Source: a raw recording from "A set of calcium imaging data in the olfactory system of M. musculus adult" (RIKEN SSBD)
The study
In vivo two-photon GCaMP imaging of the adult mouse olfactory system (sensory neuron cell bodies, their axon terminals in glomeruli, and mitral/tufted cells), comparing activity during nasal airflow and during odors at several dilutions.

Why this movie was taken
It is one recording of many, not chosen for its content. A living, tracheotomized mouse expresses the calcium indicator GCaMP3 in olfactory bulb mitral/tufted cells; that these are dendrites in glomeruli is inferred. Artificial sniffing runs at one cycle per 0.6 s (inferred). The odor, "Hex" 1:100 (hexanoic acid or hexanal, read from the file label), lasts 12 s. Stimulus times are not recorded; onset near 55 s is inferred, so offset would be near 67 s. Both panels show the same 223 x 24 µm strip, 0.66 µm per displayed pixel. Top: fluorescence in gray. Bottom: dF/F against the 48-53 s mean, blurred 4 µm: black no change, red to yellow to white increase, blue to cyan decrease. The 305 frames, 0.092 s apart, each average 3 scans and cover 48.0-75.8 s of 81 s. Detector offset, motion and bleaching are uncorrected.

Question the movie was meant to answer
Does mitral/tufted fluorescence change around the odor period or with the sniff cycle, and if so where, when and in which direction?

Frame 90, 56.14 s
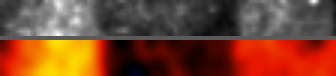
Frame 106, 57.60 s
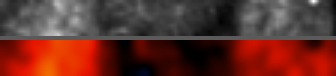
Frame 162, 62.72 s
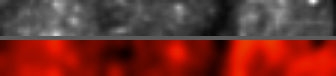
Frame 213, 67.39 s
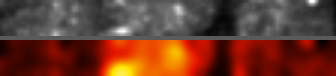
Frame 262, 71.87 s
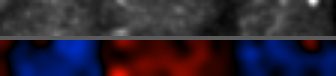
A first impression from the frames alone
Middle tufts pulse at the sniff period but about half a cycle out of step with both neighbors. Frames: middle crests at 65.38, 65.92 and 66.56 s fall in the troughs of the ends, though before odor the middle was hardly paced. A common motion or laser artifact would not give opposite phases in adjacent tissue. Inference: the middle may receive late input, perhaps exhalation-phase, or be rhythmically inhibited by interneurons its neighbors drive, firing in the gaps. Mitral and tufted cells are known to occupy different sniff phases, but antiphase appearing during the odor in adjacent glomeruli is unusual.

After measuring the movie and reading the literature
Middle glomerulus pulses opposite its neighbors during odor
While a mouse smells an odor, one patch of its smell-processing brain tissue tends to brighten in the gaps between the sniff-timed flashes of the patches on either side, in all four recordings of the one spot that were examined.

The reader's observation holds; its cause is untested. No sniff signal, sensory-terminal imaging or drug recording exists here, and the one test of cause that could be run failed: bigger neighbor pulses do not bring bigger middle swings (r = -0.15, 39 cycles).

Three adjoining mitral/tufted territories of one bulb strip were followed through a 12 s odor. The outer two pulse with a 0.597 s sniff rhythm. From 61 to 67.2 s the middle one is opposed to the left in 37 of 40 cycles and to the right in 35 of 39, across 4 of 4 movies; before odor the count is 12 of 47. Half a cycle describes the left neighbor; against the right it is 110-151 deg.

The opposition is not confined to the late odor. It holds in 35 of 39 cycles at 55.2-61 s, though tiny, grows as the middle brightens near 61 s, and continues into the large post-odor response: 18 of 21 cycles against the left, only 16 of 24 against the right. After 72 s there is no consistent phase, though 16 of 22 cycles still oppose the right.

Averaging three scans trims this rhythm by 4% and cannot invert it, and four detrending methods agree. The dark gap stays in phase. Removing lateral motion keeps 0.80 of the late-odor effect. The coefficient to the left trace changes sign with odor. Axial motion was not measurable. The rhythm is only about a third of the middle's fast variance.

I favor, at 40%, phasic suppression of the middle glomerulus at each odor inhalation, through interneurons driven by early glomeruli: it rises as the left declines and bursts after the odor. Against this, it rises rather than falls during odor, and one study found little evidence for lateral suppression of mitral/tufted calcium. Late sensory excitation, or odor inhibiting the sensory neurons directly with rebound, would look alike at one sniff period.

The record names no paper. The probable source, Iwata and colleagues on phase coding, could not be opened; its title, cited in a check, suggests that glomerular phase is its subject. The nearest paper opened, PMC6597857, already shows inhalation-linked suppression in some mitral and tufted cells. What is left is one glomerulus going from weakly in-phase to opposed at odor onset: one strip, one odor, probably one animal. Other odors, a changed sniff period, terminal imaging and GABA block would decide.

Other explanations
1. Late or exhalation-phase excitation: M has its own slow input, peaking about 0.3-0.4 s after the neighbors. For: M climbs within the odor; glomerulus-specific latencies are known. Against: does not alone explain the post-odor burst. At one sniff period lead and lag cannot be separated. About 28%.
2. Odor directly inhibits M's sensory neurons at each inhalation, with rebound after offset. For: explains opposition and burst without neighbors. Against: M rises during odor; input not imaged. The passages I read in PMC7335155 concern mixture antagonism, and only reference titles mention inhibition by odors. About 20%.
3. Crosstalk or undershoot from bright neighbors. Against: the zero-lag coefficient to L is +0.06 to +0.17 before odor and -0.20 to -0.48 at 61-67.2 s; M grows while L falls 0.23 to 0.14 and the gap stays in phase. Not excluded for the 0.012-0.014 early signal. About 4%.
4. Sniff-locked motion. Against: pre-odor M is nearly flat with the same sniff rhythm; lateral regression keeps 0.80 of the effect at 61-67.2 s. Axial motion not measurable. About 5%.
5. Chance from irregular M fluctuations. Against: random-shift p 0.003-0.006 and 37 of 40 cycles. About 1%.

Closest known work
Nearest, PMC6597857 (opened): artificial inhalation, two-photon GCaMP6f in mitral and tufted cells; inhalation-linked phasic suppression in 8 of 93 mitral and 5 of 240 superficial tufted cell-odor pairs, detection depending on baseline. Same: single units suppressed at each inhalation among others that are not. Differs: somata, 0.25 Hz inhalation; no opposed adjacent glomeruli in the passages read. Left as new: one glomerulus changing from weakly in phase to opposed at odor onset, next to two in-phase glomeruli.
PMC8059884 (opened): diverse glomerular glutamate and calcium dynamics, including slow rises to hexanoic acid; argues against lateral suppression. No antiphase in passages read.
PMC12236928 (opened): output cells of later-activated glomeruli suppressed by earlier ones. Same: early glomeruli silencing others. Differs: optogenetic and receptor-channel mapping, no repeated opposed cycles in passages read.
PMC5179112 (opened): optogenetics and model; periglomerular inhibition shifts mitral phase. Differs: no adjacent glomeruli imaged in passages read.
PMC7485133 (opened): reviews tufted-early, mitral-late respiratory timing. Differs: cell types, not glomeruli.
PMC3610170, PMC8127944, PMC9008203, PMC7335155 (opened): no matching result in the passages found.
Economo et al. 2016 (PMC6474342) and Diaz-Quesada et al. 2018 (PMC5830510): tried, not in the open collection.

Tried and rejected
Averaging as cause: each frame averages 3 scans, which lowers a 1.676 Hz rhythm to 0.962 of its size and cannot reverse its sign; blur mixes neighbors in phase, so it would weaken opposition (inference). The 48-75.8 s excerpt contains pre-odor and post-odor time. High-pass filtering as cause: four methods agree. Lateral motion: 0.063 px or less over the whole strip; regression keeps 0.69-0.80 of the odor and post-odor effect. The larger middle-crop shift is probably brightness change at crop edges (inference). Duplication, saturation: absent. Crosstalk: sign change and gap control. One bright spot as cause: subregions give 128, 138, 123 deg; the small lower-left spot is inconsistent between movies, 99 to -109 deg. Exact half-cycle to R: rejected. Neighbor pulse size predicting M swing: not found. Complete absence after 72 s: not established against R.

